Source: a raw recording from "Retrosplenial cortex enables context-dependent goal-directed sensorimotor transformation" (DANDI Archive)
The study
Thirsty head-fixed mice learn to lick for water within 1 s of a 3 ms deflection of one whisker, but only while one of two background noises plays (alternating every 20 trials). Licking after a 10 ms tone is always rewarded. The authors ask how context changes the flow of cortical activity from sensation to movement.

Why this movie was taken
One of many sessions, not chosen for what it shows. Awake mouse RD054, left dorsal cortex through the cleared skull, widefield; single cells are not resolved. GCaMP6f in layer 2/3 excitatory neurons (line inferred): brighter means more population calcium, but blood volume also alters brightness. One dF/F panel, black -2.2% to white +5.5%, relative to each pixel's 25th percentile; no haemodynamic, motion or bleaching correction for the clip. Anterior right, lateral up, midline along the bottom; top right corner is outside the brain and can flicker. Each frame averages 15 raw frames (0.15 s), so fast sequences are blurred; 0.8 px smoothing; pixels 27.8 µm, enlarged 2x. Clip 0-29.85 s. Brown noise (whisker rewarded): whisker 2.9 s, no lick response; whisker 17.0 s, first lick about 17.3 s, water; tone 29.7 s, lick after the clip. Other movements are unlisted. Approximate atlas positions (x from left, y from top, %): whisker S1 (36,42), whisker S2 (34,26), auditory (26,18), tongue/jaw S1 (61,41), tongue/jaw M1 (74,52), anterolateral motor (80,66), whisker M1/M2 (70,81), retrosplenial (43,90).

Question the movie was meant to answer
Does cortical brightness change around the whisker deflections, tone and licking, where and when, and do the two whisker trials differ?

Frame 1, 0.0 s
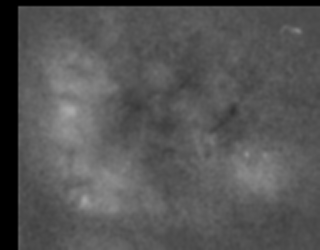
The system is the left dorsal cortex of an awake, thirsty mouse, where layer 2/3 excitatory neurons carry GCaMP6f. Spikes open voltage-gated calcium channels, calcium binds the sensor, and the pooled fluorescence of many cell bodies and their processes reports local population activity. A whisker deflection normally reaches whisker S1 through brainstem and thalamus. In other work, S1 and S2 then excite whisker motor cortex, and licking recruits anterolateral motor and tongue/jaw areas. Brown noise now signals that whisker touch is rewarded, so the experiment probes whether a brief touch is passed on to licking circuits.

Nearly three seconds before the first deflection, the cortex is already unevenly active. An arc of posterior cortex, probably visual and neighbouring association areas, is raised by roughly 1.5–2.5%, as is a frontal patch around anterolateral motor cortex by 1.5–2%. Whisker S1 and much of the sensory cortex sit near or slightly above their low baseline. No listed stimulus explains this pattern; spontaneous activity, arousal or unlisted movement could. The dark streak near the tongue/jaw areas is probably a blood vessel, where haemoglobin absorbs light, so part of this pattern may be vascular. One frame cannot show whether these regions are rising or falling.

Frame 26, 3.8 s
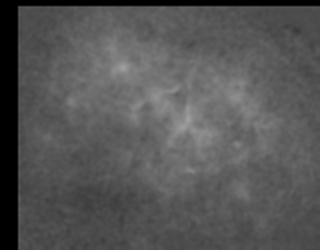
Sensory cortex is active around the first deflection, but a touch response cannot be clearly separated from the rise it sits on. Within about 0.6 s the starting posterior arc and frontal patch give way to central sensory activity, which then waxes and wanes with no listed stimulus, probably reflecting arousal or unlisted movement. Another central rise starts in the frame spanning the deflection. At 3.0–3.2 s it forms a row of foci of about 2%, from the anteromedial edge of whisker S1 through tongue/jaw S1. The S1-edge focus may be touch-evoked, but the same spot reached nearly 2% at about 2.3 s without touch, and the mapped centre of whisker S1 rises by only about 0.5%. In other mice doing whisker detection, touch first lights focal spots in S1 and S2, and after training orofacial cortex then dips (PMC8285666); neither a prompt S2 focus nor that dip appears here.

By 3.8 s, the S1-edge focus has faded, a small focus lies near whisker S2, and a weak frontolateral band persists, while posterior-medial cortex is near baseline. That S2 focus is too late to be simple fast relay from S1; later sensory feedback or spontaneous activity could explain it. No strong, compact anterolateral motor activation appears, consistent with the absence of a lick response. Thin branching lines probably mark vessels, so blood volume or slight brain motion contributes to the signal.

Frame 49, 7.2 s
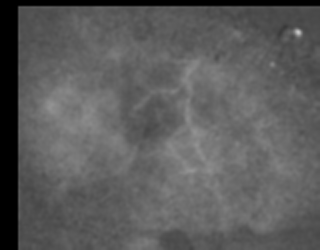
With no listed stimulus in this interval, activity keeps moving between cortical areas, so this is ongoing cortical dynamics rather than a sustained touch response. The focus near whisker S2 fades by about 4.2 s but relights more strongly at 4.5 s, to nearly 3%, showing that this site is active without touch. A patch of about 2% in probable medial limb cortex appears at 4.1 s, and raised activity follows in central sensorimotor cortex and around lateral tongue/jaw S1. At 5.1 s a compact focus of nearly 3% appears behind whisker S1, at its posterior border or in neighbouring association cortex, and soon fades. From about 6.2 s the tongue/jaw S1 region drops to near baseline while posterior cortex, probably visual and association areas, brightens; by 7.2 s that posterior rise is broader, and medial frontal cortex is mildly raised. Unlisted face or body movement, or a change in arousal, could drive this.

A low-signal zone appears between whisker and tongue/jaw S1 by 4.8–5.0 s, fades, then returns larger. Neurons there may fire less, perhaps through local inhibition, but delayed vessel dilation, with more haemoglobin absorbing light, could also contribute. The branching vessels now stand out against it, and a sharp midline edge at 7.2 s suggests blood-volume change or brain motion.

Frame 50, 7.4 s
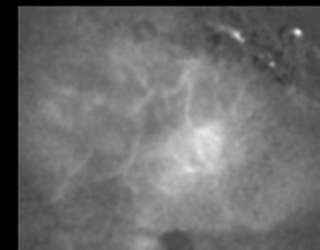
Neurons in central sensorimotor cortex become strongly active together, with no listed stimulus. Within one 0.15 s frame a patch between the tongue/jaw areas and the midline rises by about 3%, to roughly 4.5%, with an extension toward posterior-medial cortex. By its position this is probably anterior forelimb cortex, perhaps reaching forelimb motor cortex, so a limb or postural movement, with its sensory feedback, is a likely cause; its peak lies close enough to the tongue/jaw areas that face movement cannot be excluded. The rise is fast enough for GCaMP6f, whereas a blood-flow response to activity usually takes longer.

Tongue/jaw S1 and M1 rise about half as much, and anterolateral motor cortex and whisker S1 less, unlike a strong licking or whisker-touch pattern. Lateral sensory cortex rises mildly.

The low-signal zone between whisker and tongue/jaw S1 partly fills in just as quickly, so slow vessel dilation alone no longer explains it well. Vessel edges sharpen, new ones appear posteriorly and the midline edge brightens, so brain motion adds fine structure and probably part of the medial rise, which would also fit body movement.

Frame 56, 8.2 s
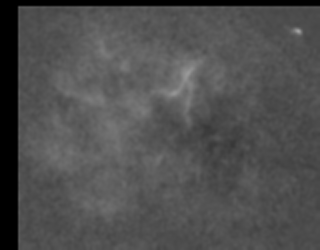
The burst in probable forelimb cortex ends, and activity passes through neighbouring sensory areas before most of the cortex returns near baseline. The patch medial to tongue/jaw S1 stays high for one more frame while lateral cortex around whisker S2, then near auditory cortex, brightens. By 7.8 s the strongest activity lies at the lateral-posterior edge of tongue/jaw S1, with smaller foci in probable hindlimb or trunk cortex and posterior visual cortex. This order would fit feedback from a movement involving several body parts, or a spontaneous wave; the movie cannot separate them.

From 7.8 to 8.2 s these foci fade, at a speed compatible with synchronous firing stopping and calcium leaving GCaMP6f. The former forelimb patch now sits slightly below baseline, probably from reduced firing or delayed vessel dilation. A branching vessel pattern outlasts the activity, so that remnant is probably vascular. Fine motion-like texture outside the brain has settled by 7.7 s, supporting brief body movement near the burst's peak. Anterolateral motor cortex shows no strong, compact focus, so nothing here resembles licking.

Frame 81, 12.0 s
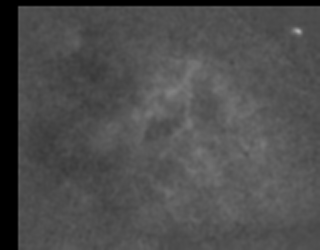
No listed stimulus falls in this interval, yet cortical activity shifts from posterior and lateral areas to sensorimotor cortex, so the network continues to change state on its own or with unlisted movement. At 8.9 s, separate foci of about 1–2% lie between auditory cortex and whisker S2, just posteromedial to whisker S1, and in posterior-medial cortex, while the former forelimb patch and tongue/jaw S1 dip about 0.7–1% below baseline. The focus behind S1 outlasts the other two, to about 9.3 s.

Weak activity of under 1% returns to tongue/jaw and forelimb cortex from about 9.8 s, and a small posterior focus appears briefly at 11.0 s. By 11.4 s the rise extends through tongue/jaw S1 into frontal motor cortex, with a separate lateral focus near S2 and auditory cortex. It is broader and weaker than the 7.4 s burst, and whisker S1 stays low, so posture, limb movement or arousal fits better than whisker touch. By 12.0 s the lateral focus has gone and tongue/jaw M1 has declined, but forelimb and medial frontal cortex stay near 1%.

The low-signal zone between whisker and tongue/jaw S1 returns from about 10.4 s, then shrinks; inhibition or blood volume could explain it. The branching pattern fades and returns along the same path, supporting a vessel.

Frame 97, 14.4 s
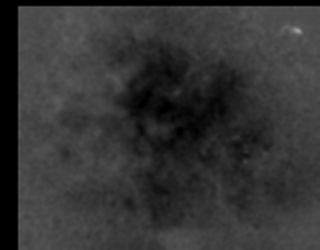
Sensorimotor cortex goes through another burst with no listed stimulus, then drops well below baseline. Weak sensorimotor activity of about 1% continues until 12.6 s, when a compact focus of nearly 2% lights the anteromedial edge of whisker S1 without any deflection, then fades by 12.9 s. Probable forelimb cortex rises at 13.2 s, with weaker posterior-medial activity. At 13.4 s a focus near whisker S2 briefly becomes the strongest site, at over 4%, so this region fires hard without touch. By 13.7 s it shares activity of 3–4% with forelimb and neighbouring probable hindlimb cortex, with a weaker rise in tongue/jaw S1. Flicker outside the brain and a midline edge at 13.2 s make brief body movement likely, with limb or whisker feedback contributing. Anterolateral motor cortex stays comparatively low, unlike strong licking activity.

At 14.0 s the forelimb area fades while lateral tongue/jaw S1 persists. By 14.4 s, cortex from the anterior edge of whisker S1 through tongue/jaw S1 falls about 2% below baseline, with a weaker medial extension. Silenced firing, perhaps through inhibition, and calcium clearance fit the speed. Vessel dilation about a second after burst onset could deepen the drop, although its centre lies lateral to the burst's peak; blood alone can produce a dip of this depth in a GFP mouse.

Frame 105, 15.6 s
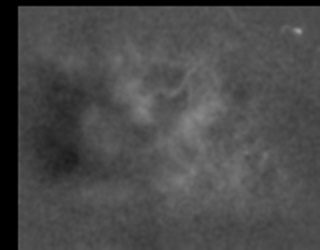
The silenced sensorimotor cortex recovers and becomes mildly active again, with no listed stimulus. Suppression holds until 14.9 s, centred on tongue/jaw S1. At 15.0 s small foci appear along the anterior edge of whisker S1, and by 15.2 s activity is clearest between whisker S1 and S2, with weaker patches posteromedial to S1, in medial sensorimotor cortex and near whisker M1/M2. Tongue/jaw S1 climbs from the deepest point, about −2%, past baseline at 15.3 s to about 1% by 15.5 s; by 15.6 s it joins a band of about 1–1.5% reaching toward probable forelimb cortex.

This fast, staggered recovery fits local circuits resuming firing, perhaps as inhibition wanes, and weakens slow vessel dilation as the main cause of the drop. Posterior cortex, probably visual, moves the opposite way: it darkens from about 14.7 s and stays roughly 0.5–1% below baseline, so the change is not global. Spontaneous fluctuation or unlisted movement could drive it. The whisker S1–S2 rise shows that such activity can arise without a listed deflection.

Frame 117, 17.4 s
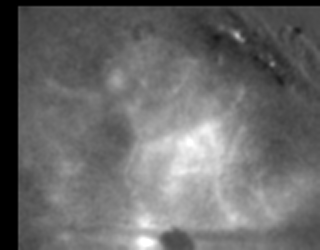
The cortex is already changing state when the second deflection arrives, then becomes strongly active around the rewarded lick. Activity spreads from tongue/jaw S1 into frontal motor cortex at 15.9 s and fades by 16.5 s. From 16.7 s probable forelimb/hindlimb cortex rises again, to nearly 3%, while tongue/jaw M1 and anterolateral motor cortex drop slightly below baseline. Both changes precede the deflection, so touch did not cause them, and the frontal dip is not the touch-evoked orofacial suppression known from a delayed-licking task (PMC8285666); spontaneous inhibition or preparatory movement might explain it.

A compact focus near whisker S2 stands out in the frame spanning the deflection and persists through 17.4 s. Touch may add to it, but the spot was already brightening at 16.8 s and lit up more strongly at 13.4 s without touch. Whisker S1 shows no separate focus beside a broad sensorimotor band. Anterolateral motor cortex remains low at 17.1 s, so no rise there is visible before licking.

By 17.4 s, around the first lick, probable forelimb cortex reaches about 5%, and frontal areas recover. Licking, limb movement and sensory feedback probably drive this, absent after the first deflection. The 3–4% rise in retrosplenial and whisker M1/M2 cortex comes with sharp midline and skull-edge shifts; a licking GFP mouse shows similar medial brightening, so motion probably explains much of it.

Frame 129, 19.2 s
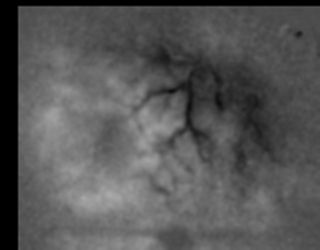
The cortex stays strongly active after the rewarded lick, then blood flow probably catches up. Probable forelimb cortex dips at 17.7 s, rebounds at 18.0 s to about 4–5%, then splits by 18.6 s into a medial focus and a weaker patch near tongue/jaw S1 and M1. Continued licking, drinking or limb movement could sustain this; anterolateral motor cortex still shows no strong focus. From 18.2 to 18.9 s brightness also broadens laterally and posteriorly: whisker S1 reaches about 3.5%, and a focus near S2 stands out at 18.9 s, both too late for the initial touch response. Whisking or facial feedback could contribute, but in a GFP mouse of the same study the same areas brighten by nearly 3% about a second after a rewarded lick, so part of this need not be calcium. By 19.2 s the sensorimotor foci fade, leaving a posterior-medial rise of about 2%.

A vessel tree, probably middle cerebral artery branches, starts to darken by 18.6 s and is clearly dark by 19.2 s, about two seconds after the lick. Whole branches darken while texture outside the brain settles, so dilation with more haemoglobin absorption fits better than motion alone. It probably also deepens the darkening around tongue/jaw cortex, making reduced firing there hard to judge.

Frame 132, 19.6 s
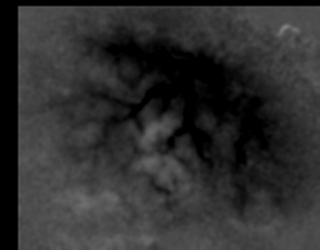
A strong rise in blood volume now overtakes the calcium signal across lateral and frontal cortex, about 2.3 s after the first lick. The probable middle cerebral artery branches widen and darken without matching bright edges, which supports dilation over brain motion. Their lateral trunks and neighbouring tissue fall below about −2%, while finer branches toward whisker S1 and posterior cortex emerge in sequence. Dilation may be spreading along the vessel walls, or thin branches may simply become detectable later because they hold less blood.

Active neurons and astrocytes can relax arteriolar smooth muscle, but the wide reach suggests that arousal or blood pressure, perhaps changed by drinking and movement, contributes.

The posterior-medial rise shrinks to under 1%, and only two weak patches remain between vessels, near the anteromedial edge of whisker S1 and in probable hindlimb cortex. Neurons may be quieting, but absorption over whisker S1, S2 and the tongue/jaw areas prevents a clear reading of their firing.

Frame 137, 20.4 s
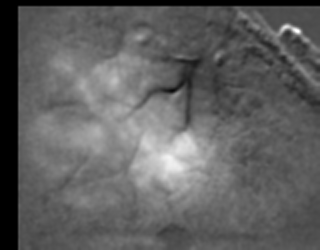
Probable forelimb and hindlimb cortex fires in another strong burst, with no listed stimulus. Skull-edge displacement is already visible by 19.8 s and grows, so body movement probably starts before the main burst, and limb sensory feedback or arousal could drive it. A small focus near whisker S2 appears at 20.0 s as limb cortex begins to rise. By 20.3–20.4 s, activity spreads through lateral and posterior sensory cortex, including whisker S1, while limb cortex reaches 4–5%. Anterolateral motor cortex only recovers to slightly above baseline, with no strong focus, so this differs from a licking-centred pattern.

The surrounding darkness lifts, mostly within 0.3 s, and the vessel tree looks narrower. Arterioles usually constrict more slowly, so rising calcium fluorescence probably brightens the tissue around vessels that still hold extra blood: the branches remain about 0.7–0.9% darker than their flanks. Motion may sharpen them. Dilation therefore remains the better reading of the earlier darkening; similar dark trees follow a rewarded lick in a GFP mouse, whose sensor does not report calcium.

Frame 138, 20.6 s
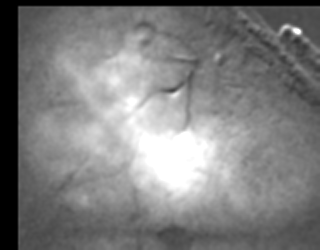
Probable forelimb and hindlimb cortex is still recruiting neurons, and now gives the strongest response of the clip so far. The separate foci merge within one frame into a patch above the 5.5% display limit, so its true peak is hidden. Synchronous firing, with calcium still accumulating in GCaMP6f, fits this speed. Limb or postural movement and its sensory feedback remain the likeliest drivers, since no stimulus is listed.

Activity also spreads outward. A compact focus appears at the anteromedial part of whisker S1 and the region toward S2 strengthens, perhaps through self-generated whisking or intracortical spread. Frontal cortex, including whisker M1/M2, rises by another 1–2%, and anterolateral motor cortex forms no focus. Retrosplenial cortex stays low, so the increase is not uniform.

The vessels keep fading as surrounding tissue brightens. Calcium fluorescence that rose equally over vessel and tissue would leave their difference unchanged, yet that difference nearly halves, so blood volume in the branches is probably falling too, or motion and scattered light blur them. A bright edge beside one branch and the persistent skull-edge displacement show that motion contributes.

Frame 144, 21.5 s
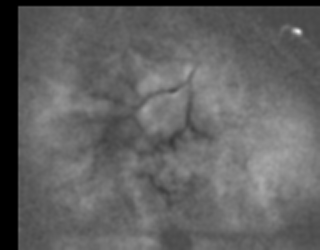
The limb-cortex burst spreads across much of the dorsal cortex and then collapses. At 20.7 s the patch above the display limit extends anteriorly, while frontal, lateral and posterior cortex rise together. From 20.9 s limb cortex falls toward its surroundings, leaving broad activity of roughly 2–4%. That sequence fits local firing, probably movement-related, followed by wider recruitment through cortical connections or arousal. Tongue/jaw M1 reaches nearly 5% at 20.9 s, and anterolateral motor cortex holds about 3% until 21.3 s, its highest level so far, though without a compact focus. Frontal activity outlasts the limb burst: by 21.5 s anterolateral motor cortex is still above 2%. Continued movement, including unlisted licking, could sustain it.

Between 21.3 and 21.5 s the signal drops abruptly, most clearly in former burst territory and posteromedial to whisker S1. Neurons falling quiet and calcium leaving GCaMP6f can explain that speed, but skull-edge displacement ends at the same moment, and in a GFP mouse the end of such motion alone can remove about 2%. Fine dark branches emerge in limb cortex about 0.8 s after the peak and darken more than the tissue beside them, so activity-driven arteriolar dilation probably contributes.

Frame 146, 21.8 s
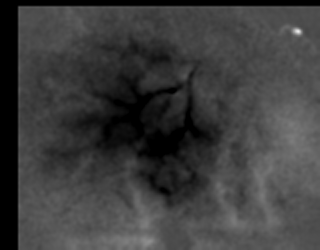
Two processes probably coincide about 1.1 s after the limb-cortex burst peaked: neurons fall quiet and blood volume rises. Within 0.3 s, tissue enclosed by the vessel branches drops from 1–2% above baseline to 1–2% below. This is fast for dilation alone, so reduced firing and calcium leaving GCaMP6f probably contribute, perhaps with inhibition.

The vessels darken first along their existing paths, then broaden and merge with a patch below the −2.2% display limit between whisker S1 and probable limb cortex. They darken more than the tissue between them, while texture outside the brain stays steady. Fading tissue fluorescence or motion alone therefore fits poorly, and the return of the 19.6 s pattern after another burst adds support for activity-driven arteriolar dilation there.

Absorption now hides firing in whisker S1. Tongue/jaw M1 has fallen to baseline, but the most anterior motor cortex stays near 1%, so its decay is slower or less masked by blood.

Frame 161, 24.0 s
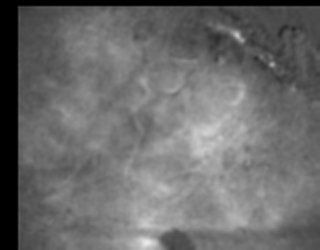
The blood-volume response recedes, then cortical firing probably pauses and rebounds into another burst, with no listed stimulus. From 21.8 to 22.5 s the dark vessel branches thin before a diffuse shadow over whisker S1 and posterior cortex clears. Arterioles may be constricting while blood still fills smaller downstream vessels, although reduced firing could also keep the tissue dark. A small low-signal patch lingers in probable hindlimb cortex.

From about 22.8 s lateral sensory, limb and frontal cortex fall together, to around −2% in places at 23.3 s, while posterior cortex is spared. Most recovers by 23.7 s. The vessel branches darken no more than the tissue beside them, so a brief shared silence, through inhibition or lost excitatory drive, fits better than another arterial dilation.

By 24.0 s most of the cortex rises 1–3%, and probable forelimb cortex, medial to tongue/jaw S1, reaches nearly 4%. Skull-edge displacement and flicker outside the brain appear with this rise, so body movement and arousal probably drive it. The motion adds bright vessel edges and probably much of the retrosplenial and midline brightening, which a moving GFP mouse also shows. Anterolateral motor cortex again forms no focus.

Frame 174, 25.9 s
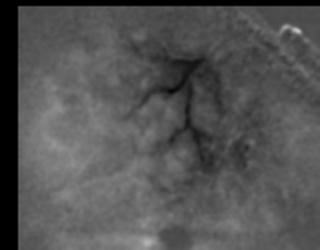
Probable forelimb and hindlimb cortex fires in another strong burst with no listed stimulus, and blood volume probably rises 1–1.5 s later. At 24.3 s two separate foci reach the display limit, one medial to tongue/jaw S1 and one further posterior and medial. They merge by 24.6 s as lateral and posterior sensory cortex joins. Two foci fit feedback from several limbs, and skull-edge displacement supports body movement. Anterolateral motor cortex forms no focus.

Limb cortex decays by 25.4 s, but cortex posterior to whisker S1, probably visual and association areas, holds nearly 3%, peaking at 3–4% at 25.5 s, and then outshines the rest of the cortex. Visual input, arousal or recurrent activity may sustain it.

From 25.4 s the lateral artery darkens, then its medial branches into limb cortex. The first thin lines have bright edges and partly reflect motion; by 25.9 s the branches are broad and dark. This third recurrence after strong activity strengthens the case for activity-driven dilation, although arousal could drive both.

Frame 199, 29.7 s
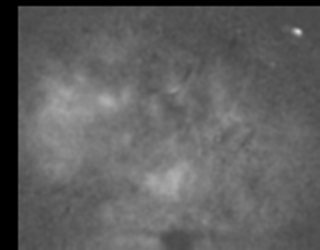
Blood-volume expansion probably peaks in the territory of the last limb-cortex burst, then recedes as neural activity returns. By 26.6 s, about 2 s after that burst, darkening has passed from the arterial branches into a patch below the display limit over probable forelimb and hindlimb cortex, which is largest near 26.9 s. The branches fade first while a diffuse core lasts beyond 27.9 s, as expected if arterioles constrict before capillaries and veins empty; in other mice the venous part of the response is also slower (PMC7556878). The match in place and delay is the clip's best evidence for activity-driven dilation, although reduced firing could deepen it.

Meanwhile, posterior-lateral cortex, probably visual and association areas, rises from about 26.9 s and spreads into whisker S1, which reaches nearly 3% at 28.7 s with no deflection. A focus lateral to tongue/jaw S1 joins by 28.5 s, and by 29.1 s activity of about 2% is broad and includes frontal cortex. Clearing haemoglobin, arousal or unlisted movement could contribute.

From 29.3 s frontal activity fades while a medial focus forms, in probable hindlimb cortex or the adjoining forelimb motor area, nearing 3% by 29.7 s. Auditory cortex shows no clear focus, but little time has passed since the tone to judge its response or that of licking areas.

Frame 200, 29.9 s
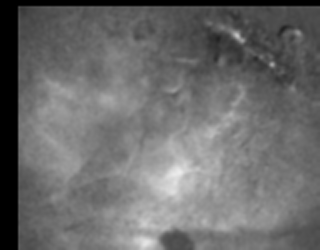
Medial limb cortex, probably hindlimb or adjoining forelimb areas, recruits more neurons just after the tone arrives, most likely with a body movement. The focus present at 29.7 s strengthens within one frame from nearly 3% to about 4–5%, while a weaker rise reaches toward tongue/jaw S1 and M1. Strong skull-edge and midline displacement appears at the same moment, so limb feedback fits; the bright, branching edges near tongue/jaw M1 and some of the medial frontal and retrosplenial rise are probably vessel or brain motion. The tone could have triggered or amplified this movement, perhaps as a startle or lick preparation, but the focus was already forming from 29.3 s, before the tone, and similar bursts occurred without one.

Auditory cortex still shows no compact focus, and anterolateral motor cortex rises only mildly before the lick. Activity around the second whisker trial was likewise stronger than around the first, but ongoing movement and pre-existing activity prevent attributing that difference to touch or context alone.

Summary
Layer 2/3 excitatory neurons report pooled spiking through GCaMP6f calcium signals, while haemoglobin in the vessels supplying them absorbs light. Both shape this movie, as does brain motion. The cortex was never at a fixed rest: activity moved between posterior, sensory and frontal areas without listed stimuli. Its dominant events were bursts in probable forelimb and hindlimb cortex, near 7.4, 13.7, 17.4, 20.7, 24.3–24.6 and 29.9 s. Skull-edge displacement or flicker outside the brain accompanied most of them, so body movement and limb feedback are likely drivers. The 17.4 s burst began before the second deflection and peaked around the rewarded lick. The 20.7 s burst exceeded the display limit over the largest area and spread across much of the dorsal cortex, including frontal motor areas, before collapsing.

After later bursts, artery branches darkened, around 19.2–19.6, 21.8 and 25.9 s, probably because blood volume rose about 1–2 s after neural activity. By 26.6–26.9 s the darkening filled limb cortex, then slowly receded. A GFP mouse in the same study shows similar dark branches and a dark core after a rewarded lick, without any calcium signal. Firing also seemed to pause briefly at 14.4–14.9 and 23.3 s.

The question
Partly. After the first deflection, a focus of about 2% appeared at the anteromedial edge of whisker S1 at 3.0–3.2 s, within a row reaching tongue/jaw S1, and faded by 3.8 s without a strong anterolateral motor focus. Around the second, a focus near S2 stood out at 17.0–17.4 s, but it was already brightening at 16.8 s, and whisker S1 showed no separate focus. Both spots also lit up without touch (S1 edge at 12.6 s; S2 at 4.5 and 13.4 s), so neither is a secure touch response. By 17.4 s limb cortex reached about 5%, around the first lick. The trials therefore differ, mostly in this broad activity. However, it began before the deflection, and both trials shared the rewarded context. GFP also brightens by 2–4% around a rewarded lick, most near the midline, so part of the lick-time rise is motion or blood. Two trials cannot separate touch from movement, arousal or blood. Limb cortex was already rising before the tone and strengthened after it (29.9 s) without a clear auditory focus; the later lick is not shown.

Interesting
1. Limb cortex bursts recur without listed stimuli. They may reflect postural movements and sensory feedback. I am fairly confident of the bursts, less of their cause. Paw and body video, with burst-triggered averages, would test timing; silencing limb cortex would test whether it drives the movements.

2. Arterial branches darken before a diffuse core in limb cortex, and the core outlasts them (25.4–27.9 s). This could show arterioles dilating and constricting ahead of capillaries and veins. I am fairly confident that blood absorption dominates, because the GFP mouse shows it too, but only moderately confident of the vessel order: onset times vary between vascular trees in mouse S1 (PMC8270975), and earlier bursts gave no such clear response. Interleaved 405 nm or green reflectance imaging, with two-photon vessel diameters, would test this.

3. Sensorimotor cortex briefly falls about 2% below baseline at 14.4 and 23.3 s while much of posterior cortex is less affected. The second dip precedes a burst, and the vessel branches then darken no more than the tissue beside them, unlike the blood-volume events. Inhibition or lost thalamic drive could silence it. My confidence is low to moderate, because blood alone can produce dips this deep; recording interneurons and thalamus during haemodynamically corrected imaging would test this.

